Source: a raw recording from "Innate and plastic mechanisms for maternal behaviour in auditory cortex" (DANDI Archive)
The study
Pups away from the nest emit ultrasonic distress calls, and virgin female mice can learn to retrieve them while co-housed with a mother and litter. The authors imaged calcium in excitatory or inhibitory auditory cortex neurons of female mice during tones, recorded pup calls and calls morphed in tempo, to ask how much of the sensitivity to calls is innate and how experience and oxytocin shape it.

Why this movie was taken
It is one of many recordings following co-housed virgins, tested for retrieval every 12 h. Mouse NV43 (C57BL/6), still classed as naive, was imaged 24 h before her first retrieval. Pup calls with changed inter-syllable intervals were played; sound times are not stored, so brightness changes cannot be tied to a sound. One grey panel: in vivo two-photon imaging of a calcium indicator (type not recorded) in excitatory neurons; a cell brightens as calcium rises with firing. The clip runs 0 to 59.14 s, 232 frames at about 3.9 per second, from raw frames 255-488 of 980. Running mean of 3 frames (0.8 s), 0.9 px smoothing, fixed contrast, gamma 0.85, enlarged 1.5-fold. No motion or bleaching correction; brief events are blurred. Scale and orientation unknown. The clip was not chosen for its content and may be uneventful.

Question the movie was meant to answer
Which excitatory neurons, if any, change in calcium during the session, when, and separately or together?

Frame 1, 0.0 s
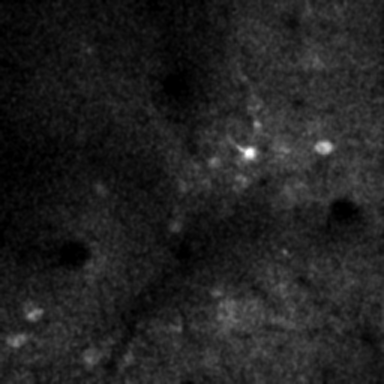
The excitatory neurons here belong to the auditory cortex of a virgin mouse living with a mother and litter, one day before she first retrieves a pup. Sound reaches these cells mainly through the auditory thalamus and local cortical connections; when they fire, calcium enters through voltage-gated channels, binds the indicator and is then pumped out over a second or so. Inhibitory neurons, unlabelled here, normally keep such responses sparse and brief. The experiment asks whether cells already respond to pup calls across a range of tempos, or whether experience, with oxytocin's help, must broaden their tuning.

At the start, few cells stand out from the dim neuropil, the mesh of labelled dendrites and axons. One compact soma with a curved process, probably a dendrite, is brightest; a rounder cell nearby and a small pair far from them are also clear, and several others are faint. A single frame cannot separate recent firing from strong indicator expression, and a steadily bright, filled soma may simply be overloaded with indicator. The dark round gaps and the unlabelled diagonal band are probably blood vessels or their shadows. The network therefore looks sparse, but its activity can be judged only from changes to come.

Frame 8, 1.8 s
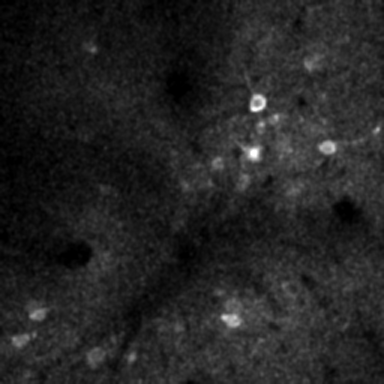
Two excitatory neurons brighten one after the other, which could mean they fired separately, but the tissue also moved, probably in depth. The lower cell, across the unlabelled band, rises first, at about 0.5 to 1.0 s. A neuron above the brightest soma, faint at the start, then climbs steeply from about 1.3 to 1.8 s into a sharp ring around its dark nucleus, with a thin dendrite. Its rise outpaces most neighbours and comes largely after the first shift, which favours a burst of spikes loading the cytoplasm with calcium.

Depth movement remains a serious alternative. The field shifts slightly, the brightest soma's process shortens, some small spots vanish, and the rounder cell changes from filled to ring-like as a process appears beside it. That cell's dark nucleus also argues against indicator overload there. Breathing or body movement could move the brain this way. A decay with the plane steady would support firing.

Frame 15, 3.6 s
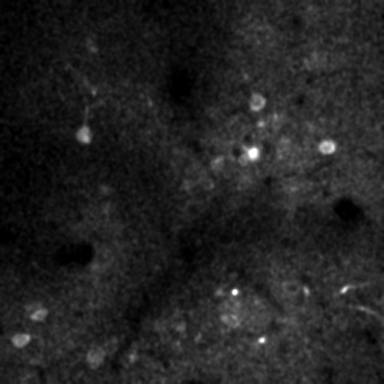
The upper ring-shaped neuron now seems to be clearing calcium: it peaks near 2.0 s, then fades smoothly to a dim ring by 3.6 s. That gradual fall, while large vessel landmarks hold their places, strengthens the case for a firing burst, although its outline also changes slightly.

As it fades, a different set of structures lights up. Across the field a previously invisible neuron appears from about 2.3 s and levels off by 3.1 s, its soma continuous with a branching dendrite. Far from it, below the unlabelled band, compact spots and curved segments brighten from 2.0 to 2.6 s. These are probably dendrites cut across or along their length, perhaps from one active neuron whose soma lies out of plane. The 0.8 s averaging cannot tell whether the two sites fired together.

Some depth drift persists: new dark gaps appear beside the brightest soma, and the rounder cell loses its process while its soma stays bright. Drift could therefore have revealed some of these branches.

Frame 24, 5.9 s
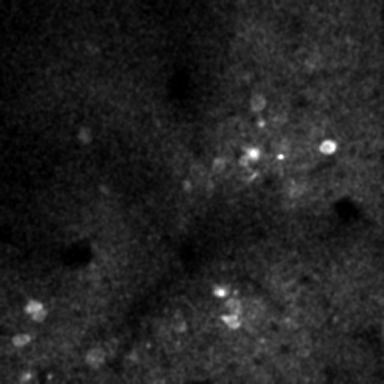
The first group of active structures is clearing its calcium while a second group loads elsewhere, so activity seems to pass between small sets of cells. The neuron across the field, with its branching dendrite, fades gradually until only a faint round soma remains. The curved segments below the unlabelled band drop faster, mostly by 4.1 s. In mouse visual cortex, calcium signals are slower in the soma than in the dendrites (PMC6974354), although a brief tissue shift near 4.4 s could also remove thin structures first.

Around 5 s, separated sites brighten within about half a second: a compact soma beside the fading spot, the rounder cell, a cell at the far corner of the field, and a small spot with an oblique segment, probably cut dendrites, near the brightest soma. The tissue is settling back by then and most of these loads outlast the shift, so shared input or coincidence explains them better than focus alone. The upper cell of the far pair follows later: it stays dim until 5.4 s, then nearly quadruples by 5.9 s beside a little-changed partner, as an independent spike burst would do.

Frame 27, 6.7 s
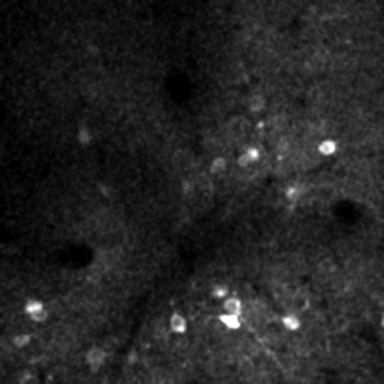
Several neighbouring excitatory neurons below the unlabelled band now load with calcium almost together, the clearest grouped activity so far. The triangular soma and a ring-shaped cell to one side brighten strongly by 6.1 s, while a soma on the other side emerges at 6.1 s and climbs through 6.7 s. The cell touching the triangular soma follows, becoming a sharp ring mainly between 6.4 and 6.7 s. Shared thalamic or local excitatory input could recruit such a group, but the averaging blurs their order, and light from the triangular soma may spill into its neighbour.

Across the band, a soma with a short process sharpens late as it loads, while the small spot and oblique segment near the earlier brightest soma fade. The surrounding neuropil and vessels keep their place and texture through this interval, so a focus change is a poor explanation. The long thin process below the group, probably a dendrite, more likely becomes visible because calcium is entering it along with the somata. The compact soma beside the triangular one dims slightly, so the group was not uniformly recruited.

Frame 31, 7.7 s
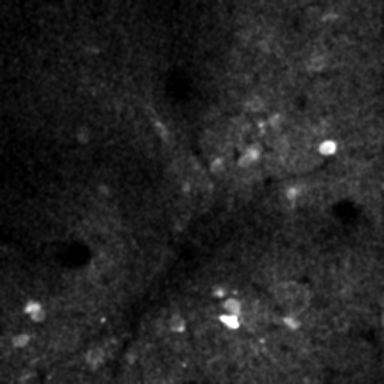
The recruited group begins to separate: the two flanking neurons clear calcium while the triangular soma stays loaded. The ring-shaped cell and the soma on the opposite side both dim steadily from about 6.9 s, and by 7.7 s are much fainter. Their decline starts while the thin process is still sharp, so it probably reflects calcium extrusion after a shared, brief burst. The triangular soma may still be firing or simply hold more calcium, but it is so bright that a modest fall would be hidden.

The process is clearest near 6.9 to 7.2 s, when it reaches the touching pair and so probably is a dendrite of one of them. It then breaks up, leaving a spot by 7.7 s, as the touching cell passes its 7.2 s peak and dims. The tissue holds still meanwhile, so the process is probably emptying ahead of its soma. Across the band, the soma with a short process also peaks near 7.2 s and starts to clear, while an oblique process emerges near a vessel at 7.7 s, probably the first sign of new calcium entry there.

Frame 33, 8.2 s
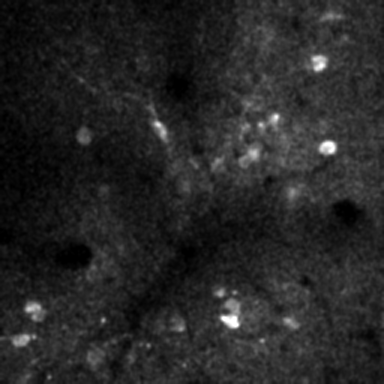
A new, scattered set of excitatory neurons takes up calcium as the earlier group keeps clearing it. The strongest case is a neuron beyond the rounder cell, away from the unlabelled band. It goes from a faint patch at 7.7 s to a ring at 7.9 s and a bright soma by 8.2 s, a rise far larger than its neighbours' and best explained by a spike burst.

The oblique process near the vessel also brightens at each step and now continues into a long, thin branch, as calcium entry along a dendrite would produce. A faint round soma farther out responds later, mainly after 7.9 s, and the lower cell of the far pair begins to rise by 8.2 s. This spread could reflect shared input, but the 0.8 s averaging cannot show synchrony.

The soma with a short process blurs and loses that process, as expected of a cell emptying the burst that peaked near 7.2 s. The vessels stay in place with no sign of tissue movement, so thin processes appearing beside a far-side soma are more likely loading than merely coming into focus. The triangular soma stays loaded.

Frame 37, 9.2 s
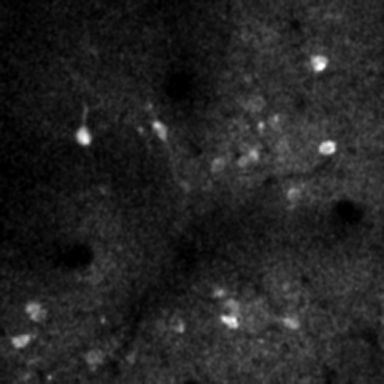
The faint round soma across the field now takes up a large calcium load, the clearest new response here. It climbs steeply from 8.2 to 8.7 s, then levels off, while an attached process, probably a dendrite, appears at 8.4 s and stays visible. A spike burst invading the dendrite would explain this, and the soma looks teardrop-shaped as the base of that dendrite fills. It sits in the same place, with the same dendrite, as the neuron that lit up near 2.3 s, so one cell has now fired twice within about 6 s.

The structure I called an oblique process now looks more like an elongated soma with a process at each end. It stays bright while the long thin branch fades by 9.2 s. At 8.7 s that branch also bends toward the round soma's dendrite, and its outer part was already lit during the round soma's first event, so its owner is uncertain.

The lower cell of the far pair joins in, doubling by 8.7 s before it fades. The tissue holds still, so these rises and the loss of thin processes beside the far-side soma probably follow calcium. The neuron beyond the rounder cell stays loaded.

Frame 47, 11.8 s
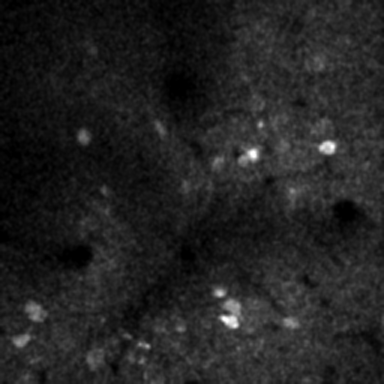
The compact soma that was brightest at the start now fires again, probably in a strong burst. It climbs from modest at 9.2 s to intense by 10.0 s, and its curved dendrite stands out by 10.5 s. The dendrite then fades while the soma stays loaded, dimming slightly by 11.8 s, as expected if thin processes clear calcium faster. Its touching neighbour changes little, and the earlier dimming argues against indicator overload.

Below the unlabelled band, the compact soma next to the triangular group and one flanking neuron also rise by 9.7 to 10.0 s; the flanking cell fades soon after. The triangular soma has a separate schedule: it falls until about 9.7 s, then reloads strongly by 11.3 s. Its long bright period is therefore at least two loads, probably two bursts, rather than one slow clearance. Shared input is possible for the earlier pair, though averaging hides the order.

The previous set clears calcium gradually: the round soma loses its dendrite, the elongated soma dims, and the neuron beyond the rounder cell becomes a faint ring. The rounder cell stays bright. Small spots emerging by the band from 11.0 s are probably active dendrites.

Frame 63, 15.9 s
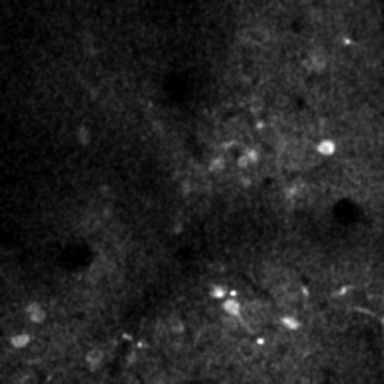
The neuron touching the triangular soma fires what is probably a strong burst, filling soma and dendrite with calcium. It is modest at 13.1 s but intense at 13.8 s, with a long, straight process joined to it, so the process I could not assign earlier probably belongs to this cell. The process fades almost completely by 14.6 s while the soma dims more slowly. The triangular soma has meanwhile fallen steeply by 13.1 s, so its long loading was not permanent overload.

The burst coincides with one of the widest recruitments so far. Between about 13.6 and 14.4 s the rounder cell, the lower cell of the far pair, the elongated flanking neuron, the neuron beyond the rounder cell, a soma just below the one brightest at the start and a spot in the band all brighten. Shared input is possible, though several rises are small.

From about 15.1 to 15.9 s, round spots and curved segments around the group strengthen together, in the same places as near 3 s. Such locked changes suggest branches of one neuron whose soma lies out of plane. The compact soma climbs too, and the touching cell's process briefly refills as its soma rebounds slightly. The soma brightest at the start keeps clearing calcium.

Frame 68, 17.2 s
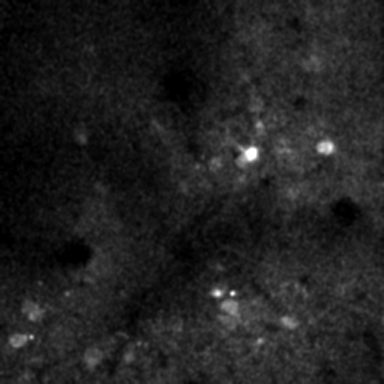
The soma that was brightest at the start fires again, about seven seconds after its last large burst. It rises modestly until 16.4 s, jumps by 16.6 s and stays intense through 17.2 s, with a short process, probably a dendrite, emerging from its side. Its touching neighbour gains little and the rounder cell dims slightly, so this looks like one neuron's burst rather than recruitment of its neighbours. Repeated calcium loading and clearance also makes steady indicator overload less likely.

Below the unlabelled band, the group is clearing calcium. The elongated flanking neuron dims, and the curved segments and nearby round spot fade to near background by 17.2 s, as thin dendrites loaded by a brief burst would. A focus change contributes, though: the touching cell loses its process abruptly by 16.4 s as a dim lobe appears beneath it, and a new spot appears beside a distant soma. That spot is weak evidence of firing.

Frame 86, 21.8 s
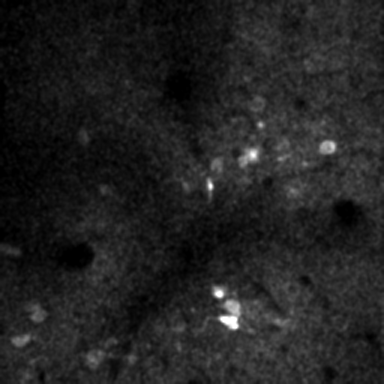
The triangular soma appears to fire strongly again: it is dim until 21.0 s, then intense by 21.8 s, with a thin process, probably a dendrite, curving away from it. The touching neuron rises earlier, mainly between 20.2 and 21.0 s, and is already past its 21.2 s peak, so the pair load with calcium in sequence, perhaps through shared local input. The compact soma beside them acts on a different schedule, brightening by 17.9 s and staying loaded throughout, which suggests sustained or repeated firing.

Across the band, a neuron just below the soma brightest at the start shows a separate transient. It emerges by 18.4 s, peaks near 19.2 s and is almost gone by 21.0 s. The soma brightest at the start clears part of its last burst by about 19.0 s, then reloads nearly to the same level by 19.7 s, so it probably fired again beside its active neighbour.

A spindle-shaped segment, probably a dendrite, flares at the band's edge from about 21.5 s, close to the triangular soma's rise. The vessels and resting neuropil are steady here, so calcium entry explains it better than focus does.

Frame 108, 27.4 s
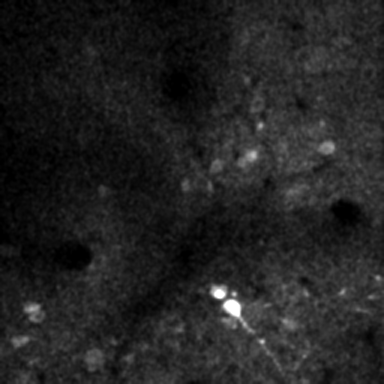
The neuron touching the triangular soma fires another strong burst, loading its soma and a long process with calcium. It stays modest through 26.4 s, then is intense by 27.4 s. The same straight process appeared during its 13.8 s burst, which strengthens my assignment of it to this cell. The compact soma also rises from 26.4 s. Short segments farther out return with the burst, in the same places as near 3 and 16 s, when this neuron was dim or clearing; they probably belong to another, out-of-plane neuron, as may the bright bead on the process. The triangular soma, mostly cleared by 24.6 s, stays dim, so this pair does not always fire together.

Before that, the upper cell of the far pair jumps at 23.6 s, rises again slightly near 25.6 s and clears over several seconds while its partner changes little, supporting independent firing. The elongated flanking neuron also brightens by 23.6 s and fades by 26.4 s, so these distant cells may have shared a trigger. The soma brightest at the start then reloads by about 25 s, its curved dendrite filling too, probably with another burst. The spindle-shaped segment loses most of its signal by 23.6 s, with a small rebound near 25.6 s.

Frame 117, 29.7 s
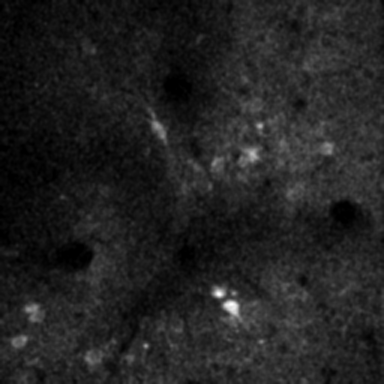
The neuron touching the triangular soma is now clearing its burst, and its dendrite empties well before its soma. The far end of the process fades by 28.2 s, the bright bead dims sharply by 28.7 s, and only a short stump remains at 29.7 s. The dendrite loses half its signal within about 0.5 s while the soma stays bright for seconds, as expected from its smaller membrane area per volume, although its intensity could hide an early fall. The short segments farther out fade a little later, mostly after 29.2 s, consistent with their being a separate neuron's branches loaded around the same time.

Across the band, an elongated cell body or thick dendrite beside a vessel emerges at 29.2 s and brightens by 29.7 s, with a thin process at each end. It lies where the elongated structure was active near 8 s, so a second spike burst of the same cell is likely. The vessels and resting neuropil do not move as it appears. At the same time the soma brightest at the start and the rounder cell reach low points, both having lost much of their earlier calcium.

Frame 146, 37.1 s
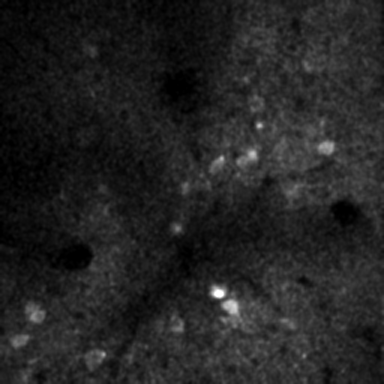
Neurons fire in a staggered series, scattered across the field. The soma brightest at the start reloads first, by about 30.5 s, with its long curved dendrite. By 31.0 s a neuron across the band, near a large vessel, goes from a faint patch to an intense soma with processes, then clears much of its calcium by 32.3 s. A distant soma flares by 31.7 s. Between 32.3 and 33.5 s the compact soma below the band, a cell touching the neuron beyond the rounder cell, and again the soma brightest at the start all rise. That soma's dendrite empties by 34.6 s and its body by 35.8 s, the order seen in its earlier bursts.

The rounder cell fills by 34.8 s and partly clears, and the upper cell of the far pair peaks with it. The spread of onsets argues against one shared trigger for all.

Below the band, the compact soma remains intense. The neuron with the tapering process rebounds at 31.0 s, then dims; the triangular soma fires briefly near 35.5 s, giving the pair a split look, and as it clears the neuron with the process rises again by 37.1 s. The isolated spot in the band at 37.1 s is where one lit near 14 s, which favours real calcium entry.

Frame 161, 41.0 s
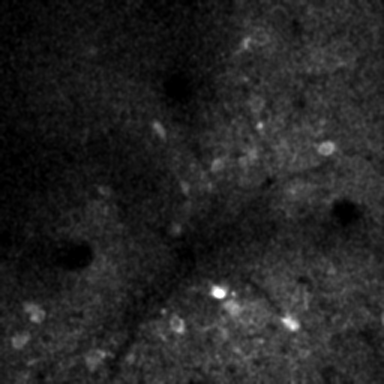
The two neurons flanking the group below the unlabelled band load with calcium together at the end. Both are faint at 40.5 s; by 41.0 s the elongated one is intense and the other forms a clear ring around its dark nucleus. They also rose together near 6 s, so a repeated pairing hints at shared input. The ring-shaped cell triples or more in step with its partner, which favours calcium entry in both.

Between them, the compact soma dips by 38.9 s, then climbs from 39.7 s to one of its highest levels, suggesting renewed firing rather than fixed overload. A small spot beside it rises at about the same time but fades by 41.0 s. That spot brightens with the other scattered segments, as near 3 and 16 s, so it probably belongs to their out-of-plane neuron rather than to the compact soma. The neuron with the tapering process keeps clearing calcium.

Across the band, the elongated structure by the vessel returns for a third time at 38.9 s and persists. Farther out, a forked process, probably dendritic, flares by 37.9 s, peaks again near 40.2 s and dims, a time course of brief calcium loads.

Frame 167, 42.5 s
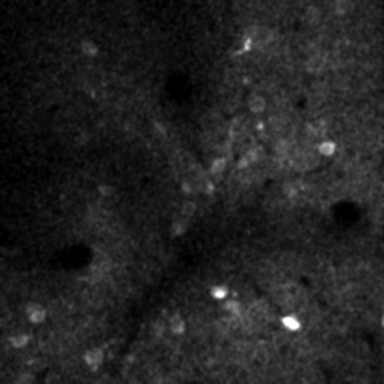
The elongated flanking neuron fires a strong, probably prolonged burst that its supposed partner does not share. Its soma climbs from 41.0 s, stays intense and swollen-looking from about 41.5 to 42.0 s, then shrinks slightly by 42.5 s as calcium clearance probably begins; its peak is too bright to time exactly. The ring-shaped neuron peaks near 41.3 s and fades over the same period. That divergence weakens my suggestion of shared input: the two may have been triggered together, but only one kept firing.

The compact soma loses some calcium until about 42.0 s, then holds, so its long loading is tapering rather than fixed.

Across the band, the elongated structure by the vessel fades after 42.0 s. The forked process, nearly gone by 41.7 s, returns sharply at 42.2 to 42.5 s, a several-fold rise in the same place as its earlier flares. The tissue shifts only slightly here, far less than the width of the process, so a spike burst refilling it is more likely than refocusing. The distant soma that flared near 31.7 s brightens weakly at the same time, and the rounder cell begins a new rise.

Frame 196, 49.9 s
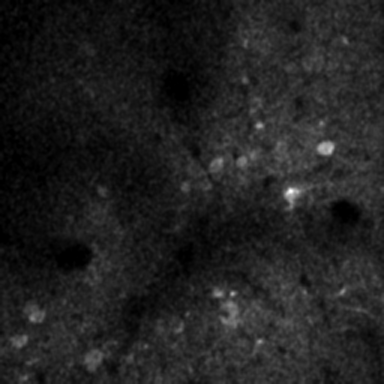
Below the unlabelled band the cells pass through a quiet stretch of calcium clearance, but firing continues across it, ending in a strong burst at its edge. The elongated flanking neuron is clearly dimmer by 43.8 s, a faint patch by 45.1 s and close to background by 46.1 s, a steady fall that fits calcium extrusion after its spiking stopped. The compact soma rebounds clearly by 45.3 s before dimming from 47.4 s, so it probably fired again before clearing. The forked process peaks near 42.8 s and is nearly gone by 45.1 s.

The rounder cell does the opposite: it about doubles by 44.5 s and stays loaded until about 48.5 s, probably through repeated spikes. A small, tapering cell at the far side flares alone near 47.9 s.

The band-edge neuron is only a faint patch through 48.6 s, yet by 49.9 s its soma is intense, with one process toward the nearby vessel and another pointing into the band. That jump favours calcium loading of soma and dendrites. The spot beside the compact soma and the thin segments farther out return faintly together, again as one set, and the triangular soma brightens slightly. The tissue is steady, so these weak changes need not be drift.

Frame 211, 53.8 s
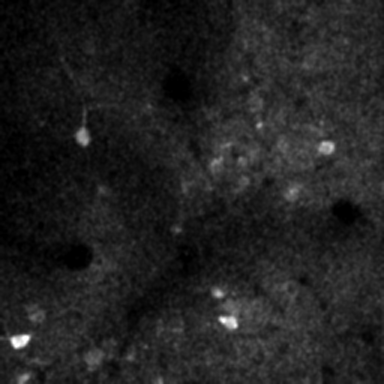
The band-edge neuron clears its burst while several scattered neurons fire, ending in the strongest loading since the quiet stretch. Its process toward the vessel fades first, by about 50.7 s, and its soma, after a small rebound near 52.7 s, is only a dim patch at 53.8 s, again emptying dendrite before soma.

Around 52 to 52.5 s several separated sites brighten together: a soma at the extreme corner of the field, the compact soma below the band, and the neuron just below the soma that was brightest at the start, which also fired near 19 s and is nearly gone again by 53.3 s. The triangular soma follows, jumping by 53.2 s and staying intense while its touching neighbour stays dim, so this burst is its own.

By 53.8 s two distant neurons have loaded almost together: the lower cell of the far pair, dim until about 53 s, and a teardrop-shaped soma across the field with a branching dendrite. The latter is the neuron active near 2.3 and 9 s. Their coincidence hints at a common trigger, but averaging cannot establish one. The tissue stays in place, so these changes reflect calcium rather than focus.

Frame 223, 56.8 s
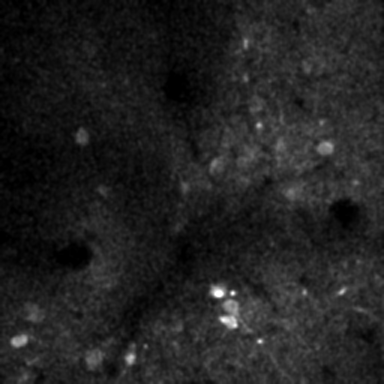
The last coincident pair of neurons clears calcium while firing shifts to other cells. The teardrop soma loses its dendrite by about 55.8 s and then dims to a patch by 56.8 s, again emptying dendrite before soma; the lower cell of the far pair dims alongside it. At the far end of the band, a small neuron with thin processes flares at 55.3 to 55.8 s and is already fading by 56.3 s, as does the small forked structure across the band, so these distant sites may share a trigger.

Below the band, the compact soma loads strongly by 55.3 s, with them, and stays intense, probably through repeated spiking. The triangular soma's recent burst falls by 55.3 s and is mostly cleared at 55.8 s; it then fires again, peaking near 56.6 s. Its touching neighbour starts to brighten as this happens, and a thin process appears where that neighbour's dendrite ran in its earlier bursts. Scattered segments and the spot beside the compact soma strengthen too, in the same places as at 3, 16 and 27.4 s. With the tissue steady, that recurrence favours the linked branches of one out-of-plane neuron.

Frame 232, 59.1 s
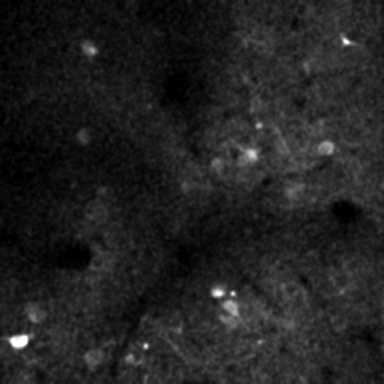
Firing passes to other sites as the group below the unlabelled band clears calcium. A soma beyond the teardrop cell brightens by 57.3 s and fades after 58.4 s, so it probably fired briefly. The soma that was brightest at the start, quiet for about 20 s, then reloads by 58.4 s with a short process. By 58.9 s the lower cell of the far pair jumps to intense, about 5 s after its last burst, with processes on both sides, as a distant neuron with one tapering process flares. Those last two may share a trigger, but their link to a sound is unknown.

The neuron touching the triangular soma peaks near 57.3 s with its straight process, while the triangular soma is already clearing. The scattered segments strengthen until about 57.6 s and then fade together, on a course that matches neither cell, so they probably belong to another neuron. The compact soma declines slowly.

The vessels and resting neuropil stay in place to the end, so the new thin processes are more likely loaded than refocused. Overall, excitatory activity looks sparse and mostly staggered, with small groups only occasionally loading together.

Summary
Excitatory auditory cortex neurons receive thalamic and local input. When they spike, calcium enters soma and dendrites, then is pumped out, while inhibition, unseen here, normally limits how many cells fire. Over 59 s, most labelled cells stayed dim and a changing minority loaded with calcium. Several neurons below the unlabelled band brightened together near 6 to 7 s, then separated, and a wider scatter of cells brightened near 14 s. The soma brightest at the start loaded again near 10, 17, 19.5, 25, 30.5, 33 and 58.5 s. The neuron touching the triangular soma probably fired strongly near 13.8 and 27.4 s, and the triangular soma near 6, 11, 22, 35.5, 53 and 56.5 s. The compact soma beside them loaded repeatedly, while its elongated neighbour burst near 41 to 42 s. A set of scattered spots and segments lit up as one near 3, 16, 28, 40 and 57 s, probably branches of one neuron whose soma lay out of plane; in mouse visual cortex, branches of one neuron carry similarly matched signals (PMC6974354). From about 43 to 49 s the group below the band was quieter, though the rounder cell stayed loaded. The tissue moved briefly in the first seconds and near 17 s, but was otherwise steady, so most changes reflect calcium rather than focus.

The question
The movie answers much of it. It clearly shows that some excitatory neurons change: the soma brightest at the start is bright at 0.0 s, dim at 9.0 s, bright at 17.2 s and dim at 41.0 s, while the large vessels hold their places. The triangular soma is intense at 7.7 s but faint at 17.2 s, the elongated neuron is bright at 41.0 s, and the lower cell of the far pair at 53.8 and 59.1 s. Most rises were staggered; small groups loaded together near 6 to 7, 13.8, 52, 53.8 and 59 s. Counted over 26 sites, onsets were not clearly more clustered than independent timing would give, a weak test in so short a clip. Averaging hides exact order. Without sound times, the movie cannot show responses to calls or tempo tuning.

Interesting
1. The compact soma below the band stays bright for many seconds, notably from about 32 to 43 s, with renewed rises near 39.7 and 45 s. After some earlier bursts it lost half its signal in about 1 to 1.5 s, much like its neighbours, so repeated firing is likelier than slow extrusion. I am fairly sure of this; targeted electrical recording during imaging would settle it.

2. The triangular soma and its touching neighbour load within about half a second of each other near 6 to 7, 21 and 56.5 s, but separately near 11, 13.8, 27.4, 35.5 and 53 s, and neither always leads. They may share input that only sometimes recruits both. Confidence is low, because light may spill between them. Faster imaging over many sound trials, then paired recording, would test this.

3. Dendrites empty before their somata. In 12 of 13 bursts measured, the dendrite lost half its signal sooner, typically in 0.3 to 0.8 s against 1 s or more for the soma, and the order held while the tissue was still. Larger surface area per volume could speed clearance, and slower somatic signals are reported in mouse visual cortex (PMC6974354). Saturation stretches the brightest somatic decays, so the size of the difference is less certain than its order; imaging with a wider intensity range would show it.

